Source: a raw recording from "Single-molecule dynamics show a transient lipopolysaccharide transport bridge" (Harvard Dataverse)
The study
The authors image single dye-labelled subunits (LptA, B, C, D or E) of the machine that carries lipopolysaccharide (LPS) from the inner to the outer membrane of bacteria (inferred to be live Escherichia coli). Fast recordings serve for tracking, slower ones for spot lifetimes; some other recordings involve induced LptC variants or LpxC inhibition.

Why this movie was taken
It is one of several recordings of untreated cells made to collect spot lifetimes. Grey is LptC, the inner-membrane-anchored subunit; tag and exact dye are unknown. TIRF lights only the side of each cell next to the coverslip; cell outlines are not shown. There is no stimulus. Exposures of 500 ms are separated by dark gaps; 150 frames, unevenly spaced (1.04-4.01 s, mean 1.29 s), cover 0 to 191.5 s of a 239 s recording. It is a spot-rich 30.7 µm crop, 0.080 µm per pixel, lightly smoothed, with a static background subtracted and fixed contrast; the brightest objects saturate. Bleaching and drift are uncorrected. Spots can also vanish by bleaching, blinking or leaving the lit zone; some may be dye on the glass.

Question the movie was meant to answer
How long do individual LptC spots stay visible, and do they stay in place or move?

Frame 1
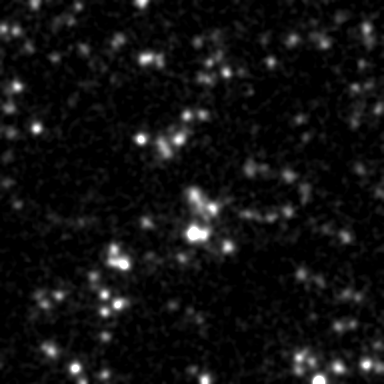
LptC is one part of the Lpt machine, which moves LPS across the envelope of Gram-negative bacteria. From other work, the ATPase LptB2 drives LptFG to extract LPS from the inner membrane. LptC, held there by a single helix, passes it to LptA, whose periplasmic bridge leads to LptDE in the outer membrane (PMC9972910, PMC6744409). LptC can therefore be confined when its complex is docked through LptA to LptDE, or diffuse in the inner membrane when it is not. The experiment asks how long each state lasts, using untreated cells that presumably keep making and exporting LPS.

At this first moment, many LptC molecules appear as compact, separate spots. A simple model inner-membrane protein diffuses at about 0.4 µm²/s (PMC4276291) and would travel nearly 1 µm in 500 ms, so these molecules probably moved less than that during the exposure. That does not show that they are held for seconds, and dye on the glass would look the same. Dimmer, diffuse patches may be mobile LptC, or molecules deeper in the evanescent field. Short groups and a row about 4 µm long fit several molecules sharing one cell, though no outlines confirm it. The elongated signals could be neighbours or one moving molecule, and the saturated ones probably hold several dyes. One frame cannot give bridge lifetimes; persistence and displacement must come next.

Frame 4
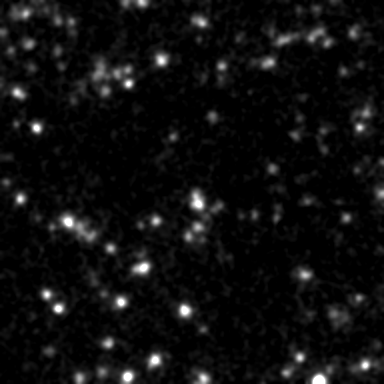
Most LptC changes place between exposures over these 4 s, while a minority stays put, so the population is probably a mix of mobile and held molecules. One well-isolated LptC spot and the saturated object hold their positions in every exposure, and so do several spots at the right side and beside the saturated object. They could be LptC docked through LptA to LptDE, but dye on the glass would behave the same.

Elsewhere, the compact group above the centre breaks up within about 3 s, while other groups appear on both sides of it. Bleaching alone cannot create new spots, so LptC is probably diffusing in the inner membrane and entering the lit zone, with blinking adding some. The central group rearranges from exposure to exposure yet stays within about 4 µm, which fits LptC moving inside one cell or a touching pair.

Crowding across the dark gaps prevents linking most molecules individually.

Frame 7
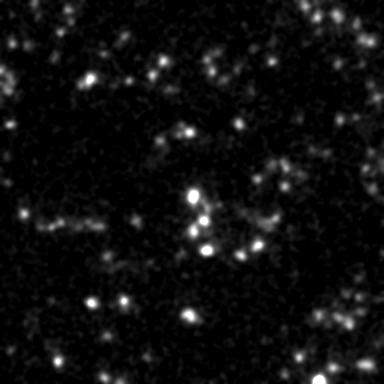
LptC keeps moving through the second four seconds, mostly within territories that persist while their contents rearrange. In the central group, LptC gathers by 5 s into one saturated, elongated object with a weaker spot at its end; by 6 s two bright spots lie about 2.2 µm apart, and by 8 s at least four spots are strung along nearly 5 µm. The simplest reading is that several LptC molecules briefly overlapped within the optical blur and then separated, as mobile inner-membrane proteins could; a stable multimer would not be expected to do this, though exchange with newly lit molecules cannot be excluded.

Left of this group, a compact bright object becomes a row of dimmer spots by 6 s and is almost gone by 8 s, so those molecules probably dispersed, bleached or left the lit zone.

The held minority persists: the spot beside the stationary saturated object does not shift, another at lower left stays within about 0.3 µm, and several at the right side keep their places at steady brightness. All could be docked through LptA, but eight seconds is too short to measure a bridge lifetime or rule out dye on glass.

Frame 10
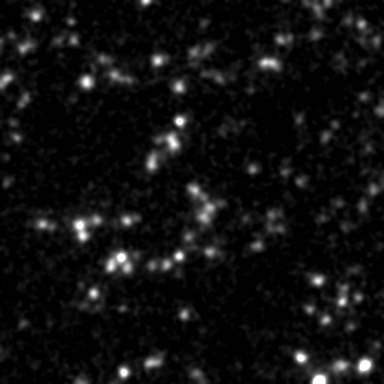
LptC keeps redistributing, but the molecules differ in how long they stay put. Below and left of the central group, a previously dim strip about 6 µm long fills with several LptC spots within about 1.3 s and stays populated through 12 s. LptC diffusing into the lit membrane could do this, but so many arriving together may also mean that a cell shifted closer to the glass. At its right end, one spot remains within about 0.3 µm across three exposures while its neighbours rearrange, as a briefly docked LptC might.

In the central group, the saturated object stays almost in place until 10 s, then leaves only a dim spot nearby at 12 s. Its molecules probably dispersed, bleached or left the lit zone; the image cannot separate undocking from dye loss.

The spot beside the stationary saturated object still holds, now for 12 s. The lower-left held spot does not: by 9 s its signal has dropped sharply, and only faint signal remains about 0.5 µm away through 12 s, while a bright spot appears more than 2 µm off. Loss of that molecule and lighting of another explains this more simply than one LptC jumping between sites.

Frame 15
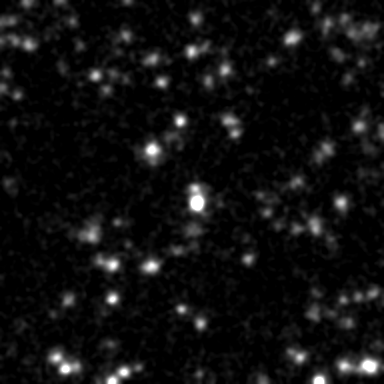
LptC keeps sorting into a mobile majority and a few held molecules, and the contrast now appears within one group. Above the central group, one spot stays in place at steady brightness in every exposure from 12 to 18 s while LptC a few micrometres away moves, merges and disperses. It could be LptC docked through LptA, though dye on the glass is not excluded. The spot beside the stationary saturated object has now held for 18 s.

Central LptC gathers from a dim 3 µm chain into one saturated object, probably several diffusing molecules overlapping again. Lower left, a curved streak about 3 µm long at 14 s shortens and brightens by 15 s, then separates into spots. Even a freely diffusing inner-membrane protein at about 0.4 µm²/s (PMC4276291) would carry only about 0.9 µm in 500 ms, so this is probably several molecules.

A row of LptC about 6.5 µm long appears at 17 s and is mostly gone by 18 s, so such filling can come and go within one or two exposures. The spot at the right end of the earlier strip is missing at 13 s, so its stay lasted only about 3 s.

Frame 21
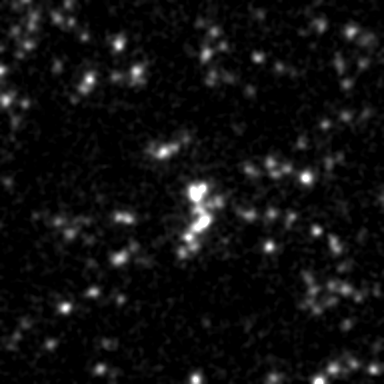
LptC in the central territory spreads out over these 8 s. One saturated object at 18 s gains a second bright spot below by 19 s, splits into two elongated patches at 23 s, and ends as a bent chain about 5 µm long. The chain has too many bright spots for dispersal alone, so more mobile LptC probably entered the lit membrane. The bend and the 23 s gap hint at two abutting or dividing cells.

At lower right, a mottled patch of LptC is conspicuous at 21 s, nearly fades at 22 s and refills by 24 s. It measures about 4 µm both ways, far wider than one E. coli cell, so it is probably several cells lying side by side, each with LptC circulating into and out of its lit membrane.

Held LptC is now both lost and gained. The spot above the centre is still in place at 19 s but missing at 21 s, ending a dwell of about 8 s. Beside the stationary saturated object, a spot that kept its place and brightness from the start vanishes between 22 and 23 s, within one exposure interval. Such a sudden loss fits a single molecule that undocked, bleached or blinked. Right of the central territory, a new spot appears at 18–19 s and holds to 26 s, as an LptC molecule arriving at a docking site would. The saturated object never moves, so dye on the glass remains plausible for it.

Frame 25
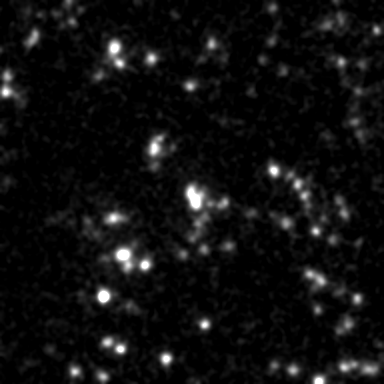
LptC again shows two behaviours: most molecules rearrange every exposure, while a few stay put. To the right of the central territory, the isolated LptC spot that arrived at 18–19 s keeps its place and brightness in every exposure through 31 s while its neighbours change, as a molecule docked through LptA to LptDE would. Its arrival during the record argues against dye stuck to the glass from the start. Another, above and right of the centre, holds until 30 s and is dim and slightly displaced by 31 s.

Above and left of the central territory, a mottled patch of LptC at 27 s becomes one saturated object by 28 s, then stays within roughly 0.1–0.2 µm while dimming through 31 s. Chance overlap of diffusing molecules explains that persistence poorly, so some LptC could be held close together, or confined in a small lit area.

The central chain loses its lower half: a bright object there at 27–28 s weakens by 30 s, leaving only faint signal. Its molecules probably dispersed, bleached or left the lit zone.

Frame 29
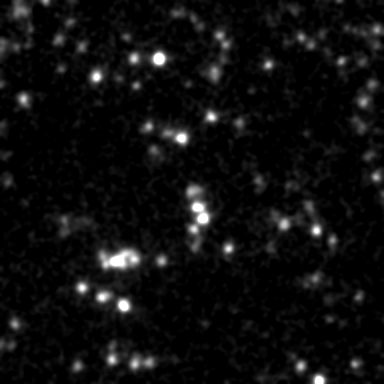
LptC keeps circulating within its territories, and the compact object above and left of the central territory now comes apart. It is still one bright spot at 32 s, already shifted by about 0.6 µm, opens into a dim arc about 2 µm long by 33 s and becomes scattered dim spots by 35 s. Those molecules were therefore together for only about 4 s, which argues against stable clustering and fits temporary confinement or repeated overlap of mobile LptC. At lower left another bright object stays within about 0.4 µm until 35 s, then broadens within one frame interval to about 3.4 µm, so more LptC probably joined it.

The central chain's lower half refills by 32–33 s, and by 36 s bright spots line up along the chain, as expected if LptC re-enters the lit membrane.

Held LptC persists too. The isolated spot right of the central territory has now kept its place for about 18 s, and a dimmer one at upper right, in view since 27 s, holds in all five exposures. Both appeared during the record and then stayed at steady brightness, which fits docking through LptA better than dye already stuck to the glass, though late sticking or a dye switching on is not excluded.

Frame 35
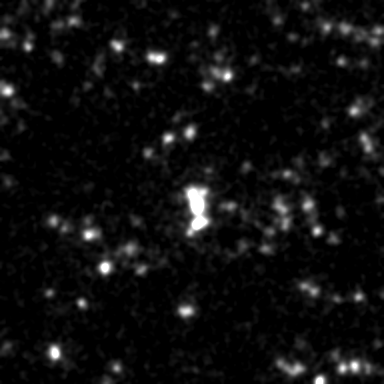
LptC refills the central territory after thinning out there. The bright chain dims to a few faint spots by 39 s, then LptC brightens over successive exposures from 40 s and by 44 s forms a saturated, waisted mass about 4 µm long, with roughly two and a half times the signal at 39 s. Bleaching alone cannot do this. LptC probably diffuses back along the inner membrane from unlit parts of the cell, though this cell tilting closer to the glass could also brighten it. The waist again allows a dividing cell or two abutting cells.

The broad object at lower left separates by 37 s into spots roughly 2 µm apart, so its molecules were overlapping only briefly.

Held LptC behaves differently: the isolated spot right of the central territory has kept its place for about 26 s and the upper-right one for about 17 s, while one in the lower-right group has stayed put since the record began. All three outlast the rearrangements around them, as docked complexes might. The first two appeared during the record, which makes them less like dye stuck to the glass beforehand; these dwells are minimum values.

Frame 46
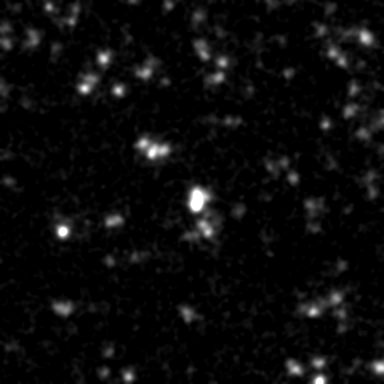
LptC keeps redistributing along the inner membrane, but in the central territory a dense core now outlasts the changes around it. The saturated core stays within about 0.8 µm from 44 to 58 s, while LptC just below it forms a bright lobe, a faint tail and separate spots in turn. Chance overlap explains 14 s of persistence poorly. LptC is more likely exchanging through a well-lit part of one cell, or partly held there, and saturation hides any turnover inside.

Above and left, LptC empties from view by 46 s, returns as a chain by 49 s, fades by 53 s and regroups by 58 s, as expected from molecules circulating in and out of the lit membrane. Below and left of the core, two bright spots about 1.1 µm apart at 53 s lie about 2.3 µm apart at 55 s and are nearly gone by 58 s.

Held LptC turns over as well. The spot right of the core blinks or is replaced after 46 s and is gone by 51 s, after about 30 s in place, and one in the lower-right group vanishes at 56–57 s after holding since the start. Nearby in that group, a new bright spot appears at 53–54 s and stays put through 58 s. The losses could be undocking, bleaching or blinking; the saturated object at the lower edge remains fixed.

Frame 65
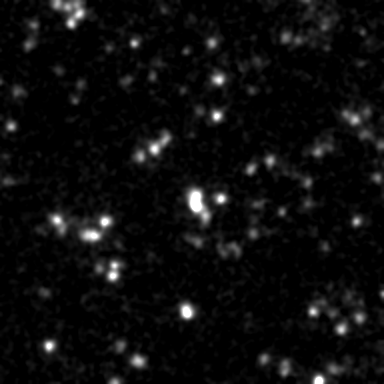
LptC keeps exchanging through the lit membrane of the central territory, where a bright core recurs but does not survive intact. The brightest part usually stays within roughly 0.5 µm, yet near 73 s it breaks into several weaker spots spread over about 4 µm, and a saturated object is back soon afterwards; the LptC around it forms a pair, a branched group, an arc, a second pair and again a compact oval. Turnover of mobile LptC through one well-lit, LptC-rich region explains this better than a fixed cluster or stuck dye.

Above and left, LptC fades from a cluster to almost nothing by 69 s, then returns by 82 s as a chain along much the same diagonal as at 62 s. That fits refilling of rod-shaped cells by inner-membrane diffusion.

Held LptC is clear elsewhere. Left of the core, a bright spot appears at 57 s, keeps its place and brightness until 71 s, is half as bright at 72 s and is gone at 73 s, as one molecule lost partway through an exposure would be. At lower right, the spot that arrived at 53–54 s holds throughout, about 28 s by 82 s. Docked LptC could dwell this way, although a single sudden loss cannot separate undocking from bleaching. The saturated lower-edge object is still fixed and bright, most like a dye aggregate on glass.

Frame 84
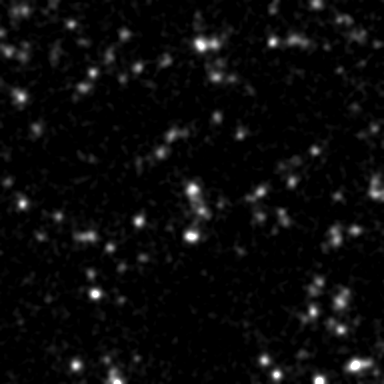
LptC in the central territory keeps regrouping. By 86 s the single saturated object has become two, about 2.6 µm apart. A large bright object remains near the upper end at 90 s, a saturated V-shaped mass forms at 100 s, and by 107 s only a weaker chain remains. A bright group that forms and dissolves within seconds argues against stuck dye there; diffusion, bleaching and exit from the lit zone probably all contribute. The V again suggests two short cells meeting at an angle.

Held LptC is clearer at lower right. Two spots about 2.6 µm apart stay in the same places for the whole 25 s, while neighbouring LptC rearranges; one of them has now held for about 53 s and the other arrived at 82–83 s. Docking through LptA to LptDE fits, and their arrival during the record makes dye already on the glass less likely. Above and right of the centre, another spot switches on at 84 s and holds to 107 s, but it sits at the very edge of a cell, so dye on the glass remains a real possibility for it.

Position alone can mislead: lower left, a bright spot at 95 s is missing at 99 s, faint at 103 s and bright again at 107 s, so return or blinking could mimic a long dwell. The lower-edge object remains fixed.

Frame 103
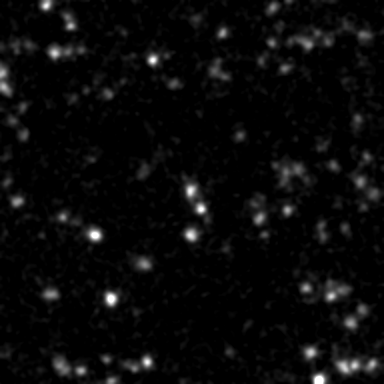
LptC floods the central territory again. Its dim chain at 111 s becomes a saturated, straight rod about 3 µm long by 114 s, contracts to a compact object at the upper end by about 120 s, and extends again by 127 s with its brightest part lower down. By 130–131 s only two weaker spots remain. The rod probably follows the long axis of one cell, filled by LptC diffusing into the lit membrane or brightened as the cell settles nearer the glass. Many dyes bleaching together within 3 s is unlikely, so dispersal or exit from the lit zone probably ends it. The dense core is thus recurrent.

Just below, LptC occupies the far end of the territory in most exposures from 107 to 126 s, but it is missing at 112–113 s, wanders over about 0.5 µm, disappears by 127 s and is back at 131 s. A single docked molecule should stay within the localisation error, so repeated visits or confinement at one cell end fit better than one held LptC.

The lower-right pair ends cleanly. One spot vanishes at about 110 s after 27 s in place, the other at about 115 s after some 61 s, each from steady brightness within a single interval, as single molecules do when they undock, bleach or blink. The lower-edge object remains fixed.

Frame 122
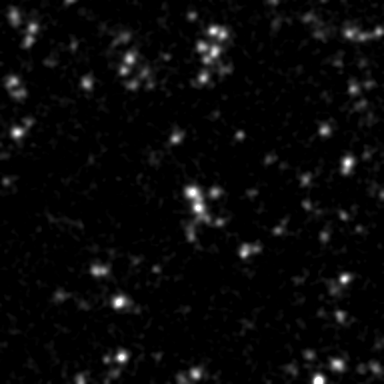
LptC keeps moving through the central territory, which returns to the same few bright places without holding there. At its upper end LptC is present in most exposures from 131 to 156 s, but the place is nearly empty at 136 s and again at 153 s, when the signal lies in an elongated patch lower down. The LptC below it forms a row of three spots at 139 s, a separate curved patch at 144 s and a branched chain by 156 s. Repeated refilling of a well-lit, LptC-rich cell end explains this better than one docked complex.

Held LptC is clearer away from the centre. At lower right, a new spot appears at 141 s and stays put through 156 s while its neighbours rearrange, as an LptC molecule docking through LptA would. Above and right, a dim, isolated spot has kept its place for about 72 s, but at the edge of a cell, so dye on the glass is hard to exclude. The reappearing spot just below the core is lost again by 135 s.

Near the top, LptC gathers into two mottled patches about 4 µm long, each with several resolvable spots by 156 s. Each patch is several times wider than one cell, so mobile molecules probably occupy adjoining cells there, and many labelled LptC have not yet bleached.

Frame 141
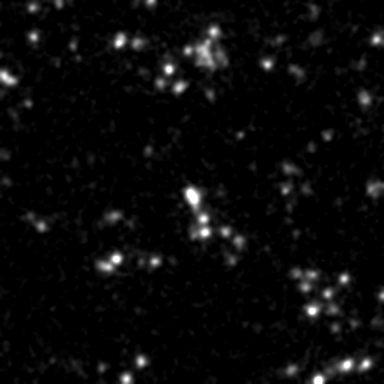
LptC held in place now stands out best away from the central territory. At lower right, one LptC spot keeps its position from 156 to 180 s, about 39 s since it arrived, while the group beside it thins at 163 s and spreads into about eight spots around 5 µm across, over several adjacent cells, by 180 s. A second spot switches on there at 171 s and stays, within about 0.1 µm of the site vacated at 115 s and just as bright. Re-docking at a persistent LptA–LptDE site would look like this, but so would the same dye recovering from a long dark state. Docking would hold such molecules while free LptC diffuses past them. The dim isolated spot above and right of the centre has now held for about 96 s at a cell edge, where dye on the glass could do the same.

The central upper end is occupied only intermittently: LptC there is dim at 163 s, forms part of a narrow rod about 3 µm long at 172 s, and at 176 s is brightest about 1 µm lower, as repeated refilling by mobile LptC predicts. Lower left, a 4 µm row at 172 s leaves one main spot by 176 s, then LptC returns by 180 s, so LptC outside the lit zone probably still supplies unbleached dye.

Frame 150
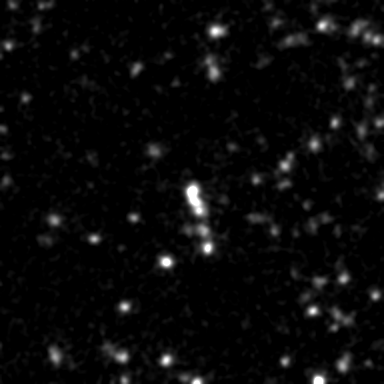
LptC remains mostly mobile after three minutes, yet the best-supported held molecules have not moved. At lower right, one spot has kept its position for about 50 s and the reoccupied site nearby for about 20 s, while the group around them shrinks and rearranges. Docking through LptA to LptDE fits, and both arrived during the record, so dye stuck to the glass from the start is unlikely. The dim spot above and right of the centre keeps its place until 188 s and is gone by 189 s, after about 105 s; undocking, dye loss and detachment from the glass remain indistinguishable.

Lower left, another LptC object stays within about 0.2 µm from 183 to 188 s and dims by 189 s; bright signal then lies about 0.5 µm away at 190 s and nearly 1 µm away by 192 s. A molecule released from its site would look like this, but so would replacement by a neighbour.

Centrally, LptC keeps the same narrow axis, its upper end dimming by 188 s and brightening by 190 s, as expected if molecules redistribute along one cell. Nearby, four clustered spots at 188 s are gone by 190 s, probably by dispersal or exit from the lit zone.

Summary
LptC is an inner-membrane subunit of the Lpt machine. From other work, LptB2FG extracts LPS and LptC passes it to LptA, whose periplasmic bridge reaches LptDE in the outer membrane (PMC9972910). LptC should therefore be slowed when docked through LptA and more mobile when not. In this movie most LptC rearranges between exposures throughout 0–192 s: about four spots in five have no partner within 0.2 µm at the next exposure. Added over time, the signal fills rod-shaped cells, many lying side by side, so the larger mottled patches are groups of cells. The central territory is two short rods, each about 2.5 µm long, meeting at an angle and much richer in LptC signal than other cells. It repeatedly thins and refills: it is dim at 39 s, saturated at 44 s, broken up at 73 s, saturated at 100 s, a chain at 107 s, a 3 µm rod at 114 s and an elongated group again at 192 s. Different groups of cells rise and fall independently and largely lose memory within a few seconds, as molecules exchanging with unlit membrane would; a change of focus cannot do this. A minority stays put for seconds to a minute or more, as docked LptC might. Clear spots fall by only about a fifth, most at lower left, so bleaching is incomplete. LPS transport itself is not visible.

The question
The movie answers partly. LptC shows both behaviours. Fifty-six stays within about 0.2 µm last 14 s or longer, where shuffling the order of the exposures leaves about 7 by chance; another untreated LptC recording gives 57 against 8. Forty-five of them lie where mobile LptC marks out cells, less than half the area, so most are probably not dye scattered on the glass. Many appear abruptly, stay at steady brightness within about 0.05 µm and vanish between exposures, as single molecules do. Examples are a spot beside the lower-edge object at 0–22 s, one right of the centre at about 18–50 s, and lower-right spots at 54–114, 82–109 and 141–192 s. Thirty-two such stays inside cells both begin and end within the record, with a median of about 30 s; stays shorter than 14 s were left out, so this is not the mean lifetime. A spot above and right of the centre holds for about 105 s, but at a cell edge where dye on glass is plausible. In one LptC recording from another day with exposures 0.5 s apart, signal fades faster and stays are shorter, as expected if dye loss truncates dwells. Bridge lifetimes therefore remain unmeasured, and these values are probably lower limits.

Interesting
1. LptC may return to a particular site. At lower right a spot leaves at about 115 s, and one of the same brightness appears within about 0.1 µm at 171 s. This could mean re-docking at a persistent LptA–LptDE site, or a long dark state of the dye. Confidence is low; two-colour imaging with LptD and blinking controls in fixed cells would test it. The spot that comes and goes below the core at 107–131 s wanders by about 0.5 µm and is a weaker case.

2. Bright LptC objects sometimes persist for seconds before separating, as at 28–32 s above and left of the centre. They could be neighbouring bridges, transient association or local confinement. Confidence is low to moderate; sparser labelling, faster tracking and photobleaching-step counts would discriminate.

3. The central pair becomes unusually bright again and again. More labelled LptC in two sister or abutting cells is the simplest cause; closer contact with the glass could add. The recurrence is clear, its cause uncertain; a membrane stain plus brightfield would help. The lower-edge object stays fixed, so stage drift is an unlikely cause.

